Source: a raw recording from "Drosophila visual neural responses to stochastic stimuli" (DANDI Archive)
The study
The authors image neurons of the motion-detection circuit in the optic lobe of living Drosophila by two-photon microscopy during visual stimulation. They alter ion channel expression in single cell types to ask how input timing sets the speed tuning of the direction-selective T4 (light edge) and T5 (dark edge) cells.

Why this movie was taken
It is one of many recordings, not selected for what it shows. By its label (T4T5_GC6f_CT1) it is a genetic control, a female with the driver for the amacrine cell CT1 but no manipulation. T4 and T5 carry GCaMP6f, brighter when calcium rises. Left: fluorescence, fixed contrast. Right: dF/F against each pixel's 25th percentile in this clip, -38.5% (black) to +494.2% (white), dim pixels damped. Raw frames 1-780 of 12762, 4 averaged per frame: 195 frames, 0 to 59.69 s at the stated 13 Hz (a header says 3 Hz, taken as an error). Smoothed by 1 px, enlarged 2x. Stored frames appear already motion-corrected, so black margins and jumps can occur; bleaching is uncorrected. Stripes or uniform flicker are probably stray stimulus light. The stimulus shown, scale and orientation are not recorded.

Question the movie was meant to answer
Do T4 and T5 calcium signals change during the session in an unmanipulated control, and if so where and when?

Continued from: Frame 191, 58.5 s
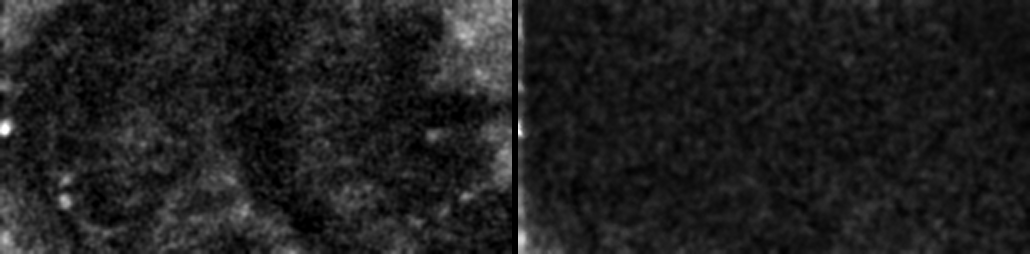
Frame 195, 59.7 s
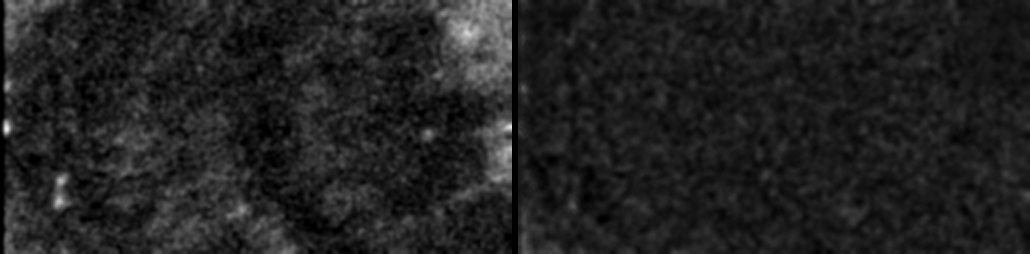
The T4/T5 population ends the clip at rest. GCaMP6f stays faint and mottled in both areas from 58.5 to 59.7 s, and no group of processes rises in dF/F. Stray light is climbing again, so another brightening of the scene has begun without yet driving cells in this plane; at the start of the clip it likewise climbed for about 4 s before any responded. The bright profile at the near edge loses its excess over baseline by 58.8 s, but as the tissue slides toward that edge, so this is movement rather than a cell falling silent. The paired profiles stay visible, shift slightly and seem joined at 59.7 s, probably through a small change of focus or position.

Over the minute, these unmanipulated cells answered with four travelling responses, near 12, 24, 34 and 46 s, each while the scene was growing lighter or darker, and with two small, stationary or slow ones, at 28 and 54.5 s, while it was steadily dim. The travelling ones fit edges crossing successive columns, light and dark in alternation and reversed in direction for the last two. Without the stimulus record, the edges themselves and the T4 or T5 identity of each area remain inferences.

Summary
T4 and T5 compare inputs from neighbouring points of the eye and depolarize to light or dark edges moving in their preferred direction, so calcium enters and GCaMP6f brightens. CT1, unmanipulated here, is known from other work to sharpen this tuning by inhibition.

The population was mostly at rest, with four brief travelling calcium responses. The first (about 12.0 to 13.8 s) and second (24.0 to 25.5 s) began at the edge of the field and moved inward. The fourth event (33.2 to 35.7 s) and fifth (46.2 to 47.7 s) moved the opposite way, along the dark band and out to that edge. A second area followed each sweep side by side with the first, usually more weakly. Two smaller events, at 28.0 s and 54.5 s, did not sweep across the field.

Stray light shows what the scene was doing. It rose from about 8 to 13.5 s, fell from 21.5 to 26 s, rose from 33 to 38 s and fell from 46 to 50 s, over nearly the same seconds in other flies of the dataset. Each sweep lies within one of these changes, and the cells were silent on the bright plateaus. Light and dark edges sweeping across the view in turn, first one way and then the other, explain this most simply, with T4 probably answering the light and T5 the dark ones.

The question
The movie answers largely for its own minute. Calcium in this control clearly changes: local groups of processes switch on and off in sequence, as at 12.9, 24.9, 34.8 and 46.2 s, with rest at 0.0, 18 and 42 s. The paired profiles stay nearly in place during most of the strong responses, so movement cannot explain them. Calcium returned to near baseline within a few seconds each time, and the slow, even lifts in brightness are stray light.

No lasting rise or fall in calcium appears, but one minute of a recording of about 16 minutes cannot describe the session. The stimulus is inferred from stray light, T4 cannot be separated from T5 by this label, and one control recording says nothing about CT1's role. The events at 28.0 and 54.5 s are less certain in cause, because tissue at the near margin brightened or shifted at the same time.

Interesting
First, the sweeps reversed. At 12 to 13 s and 24 to 25 s activity ran inward, its deeper part away from the dark band; at 34 to 35 s and 46 to 47 s it ran the other way, close to the band. Neighbouring lobula plate layers hold cells of opposite preferred direction (PMC5582866), so the two strips may be such a pair. I am confident of the reversal and moderately sure of the layers. Edges of known direction, with layers identified, would test this.

Second, both areas answered during brightening and during darkening, side by side across the dark band. They probably map the same part of the view. Answering both polarities is easier to explain with T4 and T5 terminals mixed together than with the dendrites of one type alone. T4-only and T5-only drivers could tell.

Third, the events at 28.0 and 54.5 s came in steady dimness, each with the same marginal lines and bright corner. They may be responses to motion that leaves brightness unchanged, spontaneous activity, or partly a shift in depth. My confidence in any cause is low. The stimulus record and a second, calcium-insensitive marker would decide.

